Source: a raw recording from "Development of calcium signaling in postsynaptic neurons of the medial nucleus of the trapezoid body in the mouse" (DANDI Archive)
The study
The MNTB is an auditory brainstem relay of glycinergic neurons, each driven by a giant glutamatergic synapse, the calyx of Held. The authors imaged calcium in brainstem slices from mice aged one day to three weeks, spanning hearing onset (about day 12), during receptor agonists or trains of electrical stimuli.

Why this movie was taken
It is one of many recordings made to compare calcium signalling through different transmitter receptors across ages. Here DHPG, an agonist of group I metabotropic glutamate receptors, was applied to a slice from a postnatal day 21 mouse (sex not recorded). Application time and dose are not stored. Left: widefield GCaMP fluorescence (brighter when calcium rises), not bleach-corrected. Right: dF/F relative to the first 40 s, roughly bleach-corrected; dark grey is no change, black -22.4%, white +67.3%. Background was not subtracted, nor motion corrected: paired light and dark edges suggest movement, slowly darkening cells may be bleaching, and horizontal bands or uniform shifts may be optical. 100 frames, every second raw frame, about 6 s apart, 0 to 595.2 s; pixels binned 4x4. Scale not recorded. The recording was not chosen for its content and may be uneventful.

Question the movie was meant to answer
Does fluorescence change in MNTB cells during a recording with DHPG at this age, and if so when, where and in which direction?

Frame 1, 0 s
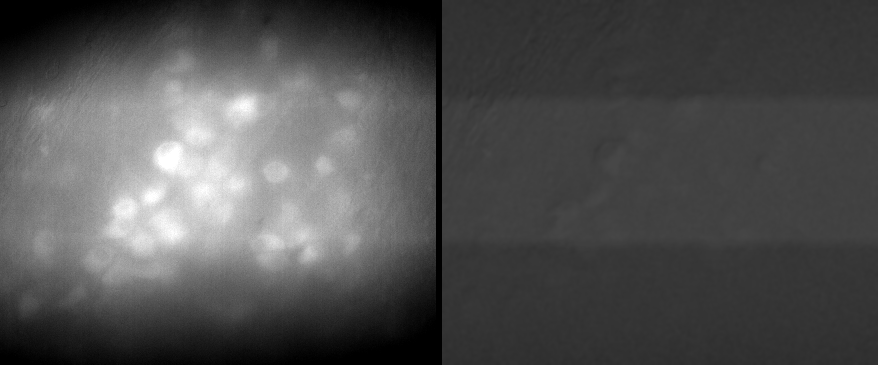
The medial nucleus of the trapezoid body here is at rest, or close to it: dozens of round principal neuron somata carry steady GCaMP fluorescence in a cluster, above a diffuse haze of out-of-focus cells and neuropil. These glycinergic neurons normally turn each spike arriving through a calyx of Held into a precisely timed inhibitory output. The calyx drives them mainly through fast AMPA receptors, but glutamate can also reach group I metabotropic receptors. DHPG bypasses the synapse and activates those receptors directly. In other neurons they couple through Gq and phospholipase C to IP3, which releases calcium from the endoplasmic reticulum, and they can also open cation channels. At P21, well after hearing onset, the test is how much of this pathway remains usable.

Somatic brightness varies widely, which could reflect GCaMP expression, depth or resting calcium; a single frame cannot separate these. Several cells have a brighter rim around a paler centre, probably because the indicator is largely excluded from the nucleus. In neonatal cortical slices, injured calcium-loaded neurons lose that exclusion and look filled [PMC11232372], but the brightest soma here cannot be judged this way, because much of its core is at the display maximum. In dF/F no soma stands out from its surroundings; the broad horizontal band crosses cells and neuropil alike, so it is optical rather than a calcium signal.

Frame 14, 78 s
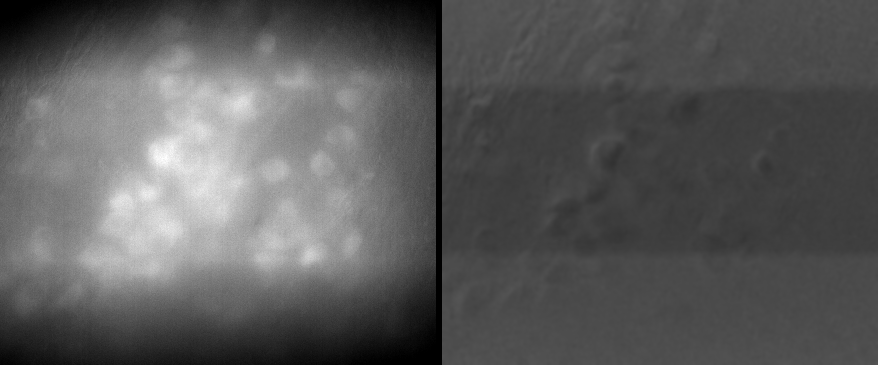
The MNTB neurons show no convincing calcium rise over these 78 s. No soma, group of cells or spreading front brightens in place, so either DHPG has not yet reached the cells or their group I receptors are not raising somatic calcium enough to show. Store release through IP3 would be expected to brighten whole somata.

What changes instead is the slice's position. The somata creep sideways and soften from the first frames onward, moving about a tenth of a soma diameter by 78 s while their contrast against the haze falls by roughly an eighth. In dF/F this appears from about 48 s as a pale edge and darker interior at the brightest soma and then its neighbours, and the relief strengthens through 78 s. A steady drift that also carries cells out of focus fits, perhaps from perfusion or tissue relaxation. The darker somata therefore cannot be read as falling calcium, although some bleaching may contribute.

The large brightenings of the outer field around 30 to 36 s and 60 to 66 s cross cells and neuropil alike and each end within a single 6 s step, supporting the earlier optical reading of the bands.

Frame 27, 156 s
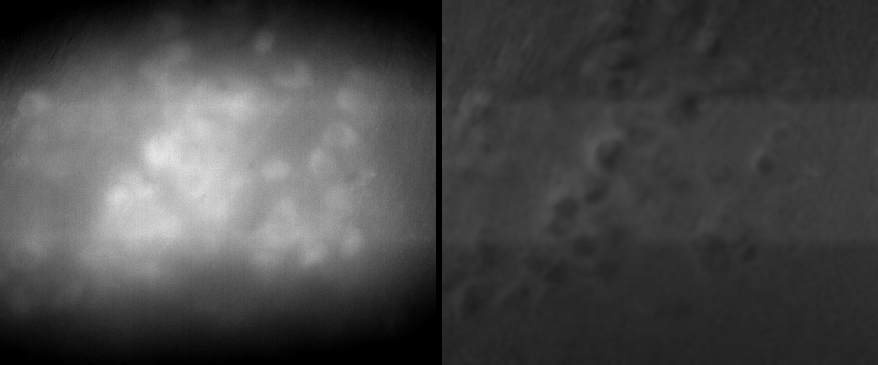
The MNTB neurons still show no calcium rise that could be attributed to DHPG. No soma brightens in place, and no front crosses the nucleus as drug wash-in might produce. Instead, more somata, especially in the dense cluster around the brightest cell, darken gradually from 78 to 156 s, many now as whole discs rather than only as edge pairs.

Slow loss of focus probably explains most of this. The clustered somata blur into one another, while a few cells at the margins of the nucleus show clearer rims around paler centres, as if the focal plane were passing into a different layer of cells. Faster bleaching of somatic GCaMP than of the surrounding haze could add to it. A true fall in resting calcium cannot be excluded, but nothing here requires it. The outer-field swings, bright at 90, 120 and 132 s and dark by 144 s, span cells and neuropil together, so they remain optical. Whether DHPG has arrived is still unknown.

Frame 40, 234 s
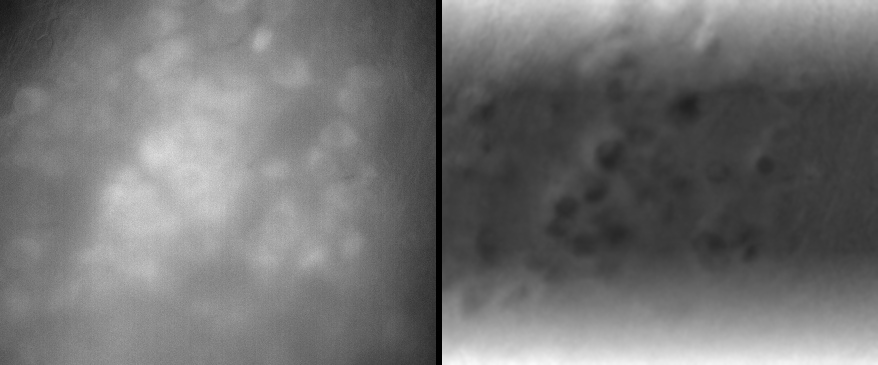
The MNTB neurons still show no somatic calcium rise attributable to DHPG by 234 s. Instead, the places where scattered somata first lay keep darkening slowly relative to their surroundings, most clearly within the dense cluster and in one cell at its upper margin. They stay dark whether the outer field is near baseline, as at 192 s, or bright, as at 180 and 210 s, so those optical swings do not cause the darkening.

The slow, one-way course fits continuing drift and loss of focus, with some bleaching of somatic GCaMP, better than receptor-driven store release, which would raise fluorescence. Cells at the margins support a focal plane passing through successive layers: one rimmed neuron is crisp at 180 s and softer by 234 s, while the small bright cell above the cluster becomes sharper and stands about 13% above its surroundings at 234 s, against 12% at 162 s. So gradual a gain, arriving with a crisper outline, looks like focus, although a small calcium rise in that one cell cannot be excluded. A small fall in resting calcium elsewhere also remains possible. The brightening across the outer field includes cells and neuropil together and is not a DHPG response.

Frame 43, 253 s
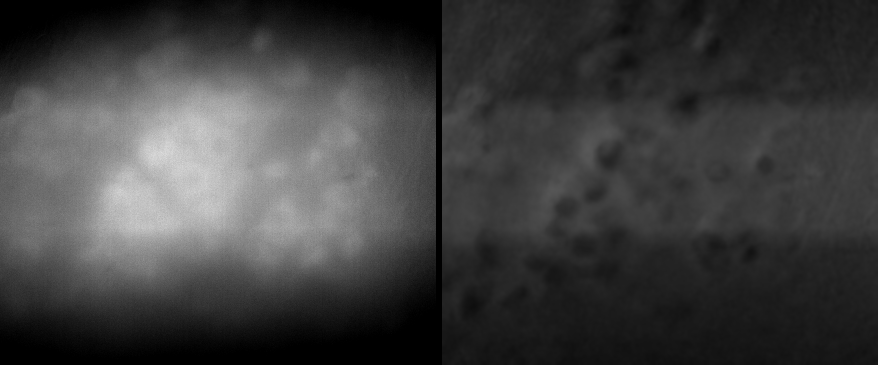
The MNTB neurons stay without a detectable calcium response from 234 to 253 s. The same somata in and around the dense cluster remain dark relative to their surroundings, with no brightening in place, no recovery and no clear further fall. Over so short an interval, that steadiness is compatible with slow bleaching and lost focus, and gives no sign of DHPG starting to act through store release or cation entry.

The outer field dims in a single step by 240 s and stays dim, taking cells and neuropil with it along straight boundaries, so this is lost illumination or detection, not calcium being cleared. With that glare gone, several somata below the cluster and at the upper margin also stand out as dark discs or light-dark pairs. The brighter field probably masked them at 234 s, so their appearance does not mean new cells have responded. Small, slow calcium changes could still be hidden.

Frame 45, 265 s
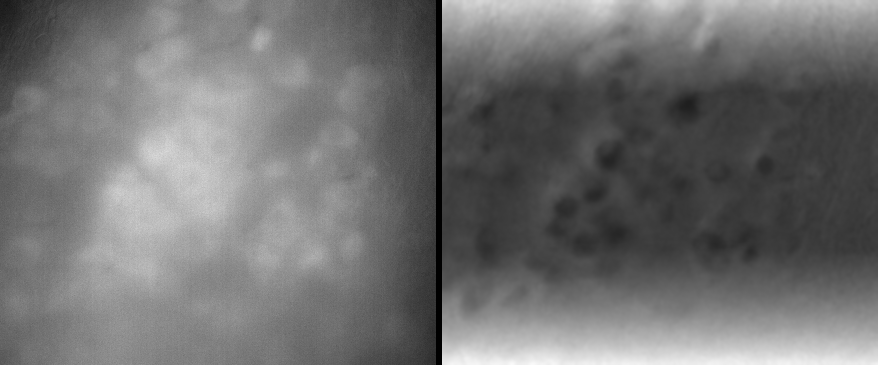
The MNTB neurons still show no calcium rise attributable to DHPG. Somata in the dense cluster keep the same positions and remain darker than the tissue around them from 253 through 265 s, with no brightening in place and no recovery. Nothing here suggests store release or calcium entry large enough to register in the soma.

The tissue above and below the cluster holds steady to 259 s, then brightens strongly in a single 6 s step. Cells, neuropil and empty-looking background rise together along straight boundaries, while neurons in the central strip barely change, so this is an optical shift and not a calcium wave. The small bright cell above the cluster gains intensity along with its surroundings, so it is not a lone responder. The dark discs below the cluster fade again under the added light, which supports the earlier view that glare masks them. Small responses in these outer cells would be unreadable across this step.

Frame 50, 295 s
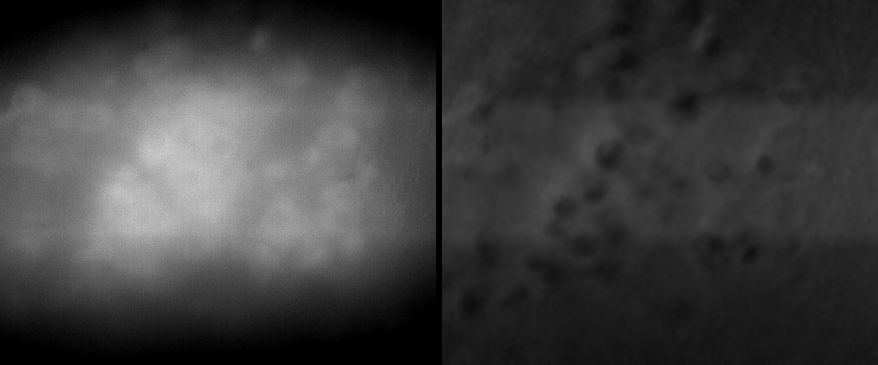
The MNTB neurons remain without a detectable calcium response to DHPG from 265 to 295 s. No soma in the dense cluster brightens or recovers in any frame. Spontaneous slow oscillations that depend on metabotropic glutamate receptors last a median of about 18 s in striatal neurons [PMC3893197], and nothing of that kind appears in these cells. Transients shorter than the 6 s sampling, or calcium confined to fine processes, could be missed. The somatic deficits still deepen slightly, too slowly to catch from one frame to the next, so drift, defocus and bleaching are continuing and not finished.

The outer tissue stays bright through 289 s, then dims in one step by 295 s, cells and neuropil together along straight boundaries, so this is again optical. The central strip also dips by a few percent at 283 and 295 s, cells and neuropil together, which points to the light and not to calcium. The small bright cell above the cluster dims with its surroundings, and the dark discs below the cluster reappear where they were before. Both behaviours support the masking explanation over any change in those neurons' calcium.

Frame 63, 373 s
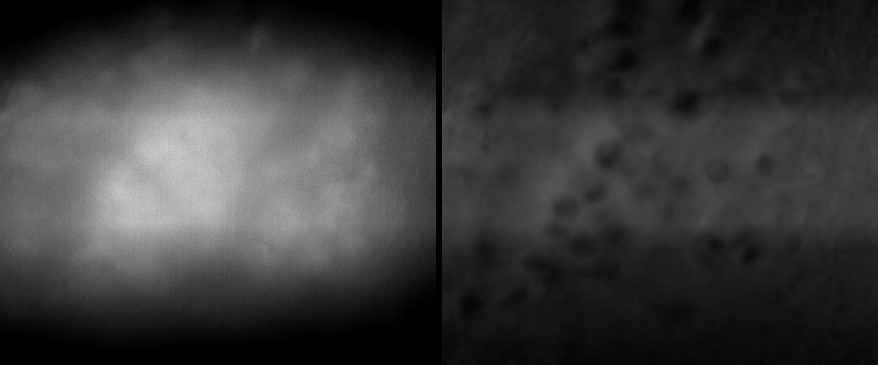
The MNTB neurons still show no calcium rise attributable to DHPG through 373 s. No clustered soma brightens in place, so neither a sustained plateau from cation entry nor slow store-release oscillations register at this sampling. The neurons continue to fade gently instead: most dark discs deepen a little between 295 and 373 s, while the somata themselves drift on and blur further into the haze. So gradual and shared a change fits defocus with some bleaching better than a drug response, though a small calcium decline remains possible.

The clearest view comes at 361 s, when the outer field is close to its baseline level: the same cells remain darker than the neuropil and no new soma stands out. The outer field otherwise alternates between bright (307, 337 and 349 s) and dim (319 and 373 s), cells and neuropil together, so these swings remain optical. The small cell above the cluster keeps its light-dark pairing throughout, which fits displacement, and it too is losing contrast by 355 s.

If DHPG has reached the slice, which is unknown, receptor coupling may be weak at P21, resting stores poorly filled, or small rises buffered below what GCaMP reports; the movie cannot choose among these.

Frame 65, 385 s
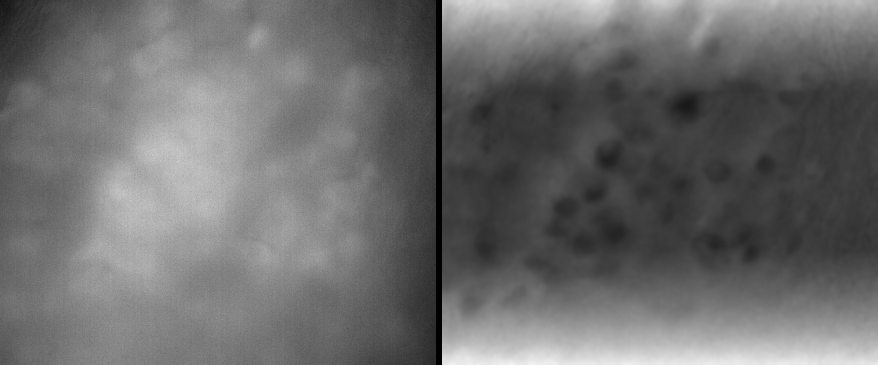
The MNTB neurons again show no calcium rise attributable to DHPG between 373 and 385 s. The clustered somata keep the same positions and stay darker than the neuropil between them in all three frames, none brightening in place or recovering, so neither store release nor cation entry registers in the soma.

The one large change falls between 379 and 385 s, when the tissue above and below the cluster brightens together, cells, neuropil and nearly empty background alike, in a band running straight across the slice. Calcium would have to rise in all these compartments at once, so this is another optical step. Somata at the lower edge of the cluster look darker against the now evenly lit central strip, while those farther below fade into the glare. Because both follow the light boundary and not cell identity, they are contrast effects and not opposite calcium responses. Slow bleaching and displacement remain the likeliest causes of the persistent dark somata.

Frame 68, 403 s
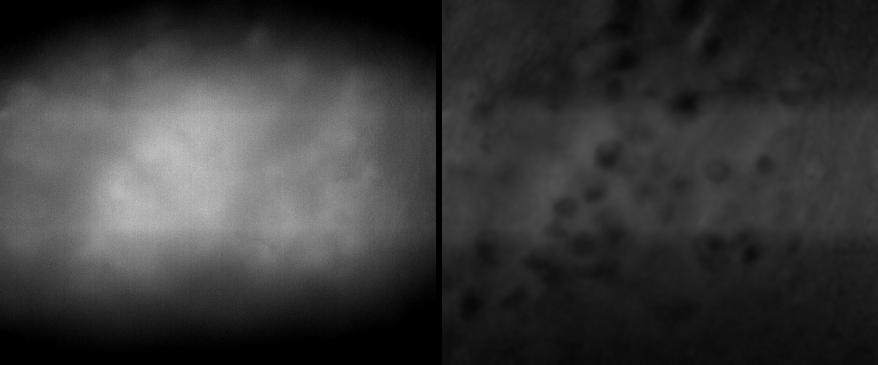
The MNTB neurons still show no calcium rise attributable to DHPG between 385 and 403 s. The clustered somata keep their positions and stay darker than the neuropil between them in all four frames, with no brightening in place, so neither store release nor cation entry registers in the cell bodies.

The tissue above and below the cluster is unchanged to 391 s, falls close to its baseline level at 397 s, then drops below it at 403 s. Neurons, neuropil and nearly empty background dim together along straight boundaries, so light was lost and calcium was not cleared. The lower boundary now cuts through the cluster, and the neurons beneath it darken along with the tissue around them, which rules out reading them as a group with falling calcium. The cells below the cluster and at the upper margin regain their dark outlines where they were before, again fitting glare masking. A small, slow calcium decline in the persistently dark somata still cannot be separated from bleaching and drift.

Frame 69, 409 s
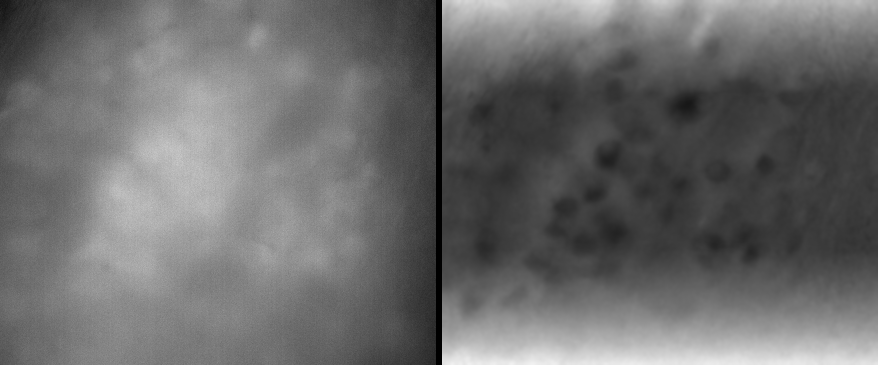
The MNTB neurons still show no calcium rise attributable to DHPG between 403 and 409 s. The clustered somata keep their positions and stay darker than the neuropil between them, with none brightening in place, so neither store release nor cation entry registers in the cell bodies.

The tissue above and below the cluster swings from below baseline to well above it within this single 6 s step, cells, neuropil and nearly empty background together, so light returned and calcium did not surge. Neurons just below the cluster, dimmed at 403 s, brighten with the tissue around them, confirming that their earlier darkening was not a calcium fall. Some remain as faint dark discs within the glare, so it masks their deficit without removing it. The dark cell at the cluster's upper margin also persists as the light boundary moves past it. These deficits therefore belong to individual somata, probably through bleaching, drift and lost focus, although a small calcium decline remains possible.

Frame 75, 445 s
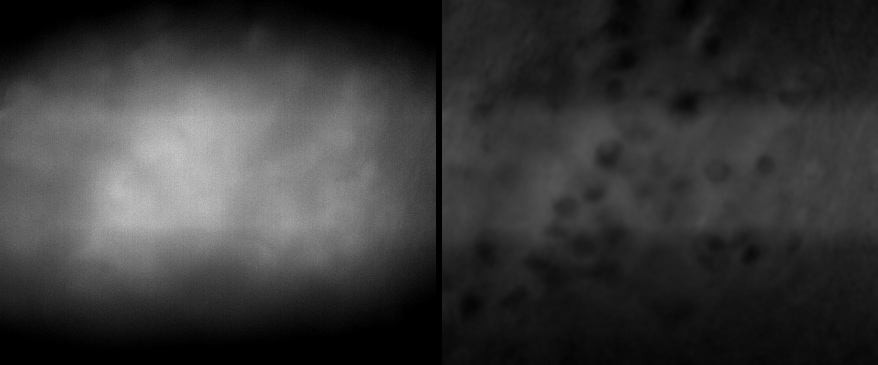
The MNTB neurons still show no calcium rise attributable to DHPG between 409 and 445 s. Frames under matching light (409 to 421 s, then 433 and 439 s) allow a direct comparison: the clustered somata keep the same positions and relative darkness, none brightening in place, recovering or clearly falling further. A plateau from cation entry or a slow store-release wave large enough to register should have broken that sameness. Brief transients between samples could still be missed.

At 427 s the outer field returns close to its baseline level, giving an even view across the nucleus, and the dark cells within, above and below the cluster all reappear where they were, with no pale soma among them. By 445 s the outer field falls below baseline, and the lower part of the cluster darkens with its neuropil along a straight boundary, so this is lost light and not calcium clearance. The lasting deficits still fit bleaching, drift and defocus, without excluding a small decline in resting calcium.

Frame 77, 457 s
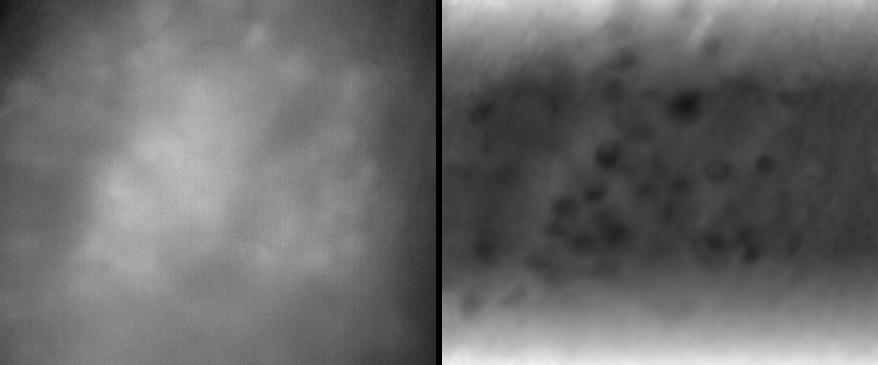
The MNTB neurons still show no calcium rise attributable to DHPG between 445 and 457 s. The clustered somata keep their positions and stay darker than the neuropil between them in all three frames, with none brightening in place, so neither store release nor cation entry registers in the cell bodies.

The outer tissue recovers from below baseline to close to it at 451 s, then rises well above it by 457 s, neurons, neuropil and nearly empty background together. The lower cluster, dimmed at 445 s, brightens with its neuropil as the straight boundary moves away, so this is returning light and not a delayed response. At 451 s, under the most even light, the same dark somata appear within and around the cluster, and no pale soma joins them. The elongated cell below the cluster then fades into the glare, while the small cell above keeps its light-dark pairing, which fits displacement. The lasting deficits show no clear recovery or deepening, so bleaching, drift and defocus remain their likeliest causes.

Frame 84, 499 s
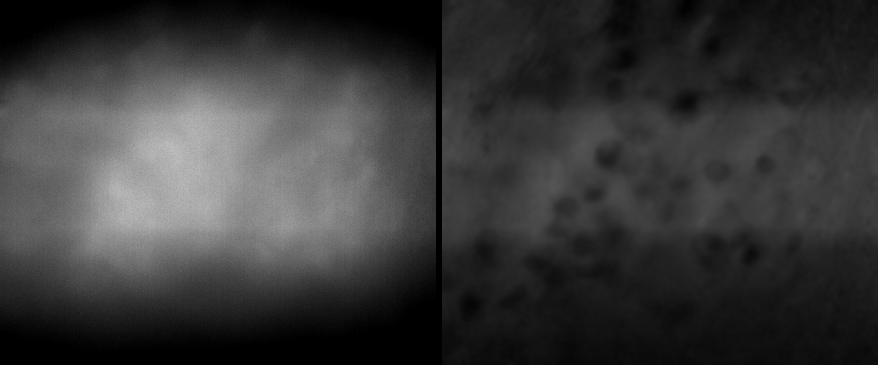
The MNTB neurons still show no calcium rise attributable to DHPG between 457 and 499 s. Two pairs of closely matched bright frames, at 457 and 463 s and again at 487 and 493 s, bracket about half a minute. Across it, the clustered somata keep the same positions and relative darkness, none brightening in place or clearly falling further. A sustained calcium rise large enough for GCaMP to report should have shown, although brief or small ones could be missed.

The outer tissue dims at 469 and 481 s, recovers by 487 s and dims again at 499 s, neurons and neuropil together along straight boundaries, so light is lost and calcium is not cleared. The elongated cell below the cluster darkens with its surroundings and becomes easier to see each time, then fades into the glare, so it is not oscillating. The stable deficits suggest that any bleaching or drift is now slow; a small earlier decline in resting calcium remains possible.

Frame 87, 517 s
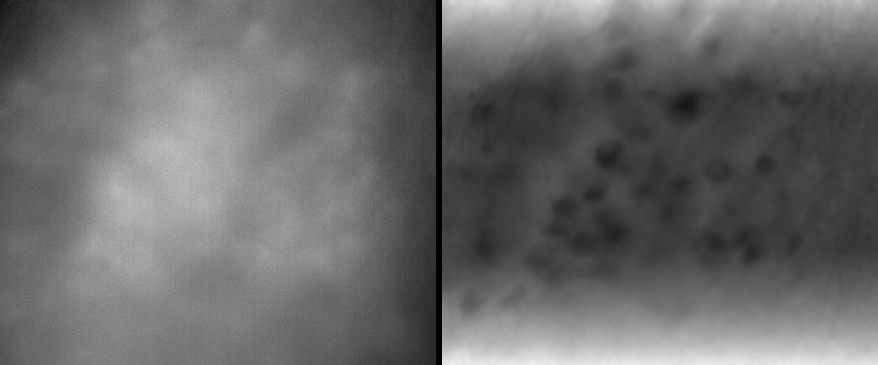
The MNTB neurons still show no calcium rise attributable to DHPG between 499 and 517 s. The clustered somata keep their positions and stay darker than the neuropil between them, with none brightening in place, so neither store release nor cation entry registers in the cell bodies.

The outer tissue goes from below baseline to well above it by 505 s, then holds almost level to 517 s. Neurons, neuropil and nearly empty background rise together, so light returned. The lower cluster, dimmed at 499 s, brightens with its neuropil while its individual cells stay darker than their surroundings. The elongated cell below the cluster and its neighbour likewise persist as faint dark shapes in the glare, so neither has responded.

Under the matched light from 505 to 517 s, the somatic deficits neither deepen nor recover. This again suggests that any bleaching or drift is now slow, although a small earlier fall in resting calcium remains possible.

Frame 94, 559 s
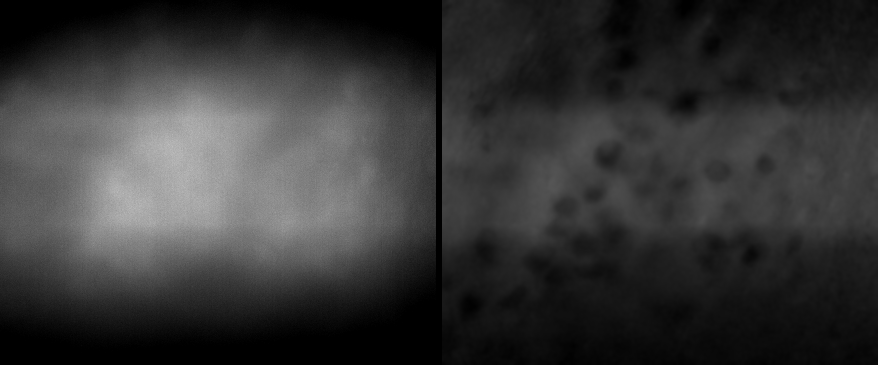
The MNTB neurons still show no calcium rise attributable to DHPG between 517 and 559 s. Under closely matched bright light at 517, 529, 547 and 553 s, the clustered somata keep the same positions and relative darkness, none brightening in place or recovering, so neither store release nor sustained cation entry registers in the cell bodies. At 541 s, when the outer field is near baseline, the same dark somata stand out across the nucleus and no pale one joins them.

The outer tissue dims at 523 s and most deeply at 559 s, neurons, neuropil and nearly empty background together. The lower cluster darkens only below the straight light boundary, while the cells just above it hold steady, so this is lost light and not calcium clearance.

Any further bleaching or drift is too slow to see over these 42 s. An earlier small decline in resting calcium, or brief transients between samples, remains possible.

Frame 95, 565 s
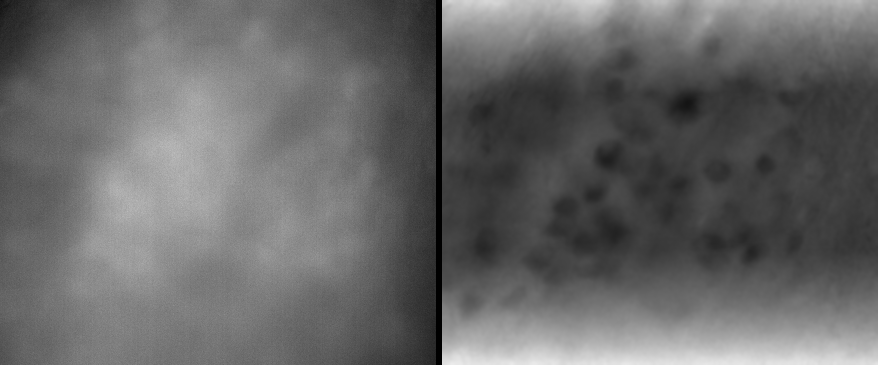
The MNTB neurons still show no calcium rise attributable to DHPG between 559 and 565 s. The somata in the upper part of the cluster, which the light change barely reaches, keep the same positions and the same darkness relative to the neuropil, so neither store release nor cation entry registers in these cell bodies.

The outer tissue swings from its deepest dimming to well above baseline in this single step, neurons, neuropil and nearly empty background together, so light returned and calcium did not surge. The lower cluster brightens with its neuropil, yet each soma there stays darker than its surroundings, as expected if its deficit is its own and the added light is shared. The elongated cell below fades to a faint shape in the glare once more.

With the recording nearly over, a late, sustained somatic response looks unlikely, though small or brief ones could be missed. Earlier bleaching, drift and defocus still best explain the dark somata.

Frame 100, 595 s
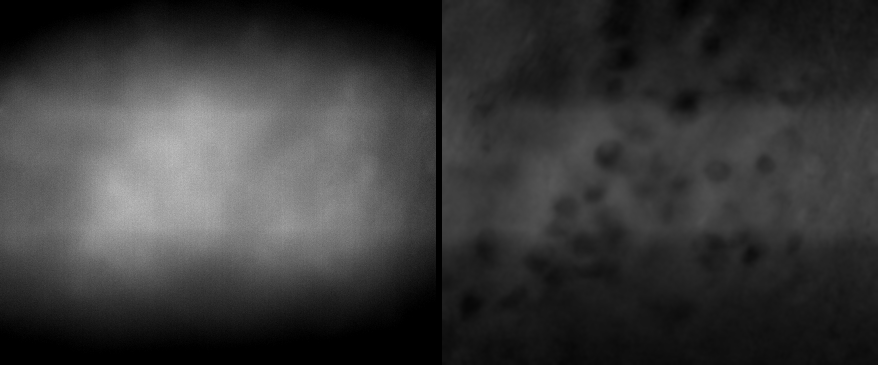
The MNTB neurons end the recording without a detectable calcium rise attributable to DHPG. Under matched light, bright at 565 and 583 s and dim at 577 and 595 s, the dark discs of the cluster hold the same darkness relative to the neuropil, with no soma brightening in place or recovering. At 571 s, with the outer field near baseline, the same dark cells appear across the nucleus and no new pale one joins them. The outer tissue's swings take the lower cluster and its neuropil along together, so they remain optical.

Across the whole movie, the main cell-specific change is a slow darkening where somata first lay, fastest early and slowing without a sharp stop. The discs keep their places because dF/F compares each point with its own baseline; the neurons have meanwhile drifted, some by up to about half a soma diameter, and blurred into the haze. Drift and defocus, with some bleaching, probably explain the darkening, although a small fall in resting calcium cannot be excluded. The absence of a rise would fit weak group I receptor coupling to calcium at P21. It cannot establish this, because drug arrival is unconfirmed, no other stimulus shows that these cells could respond, and small or brief transients could be missed.

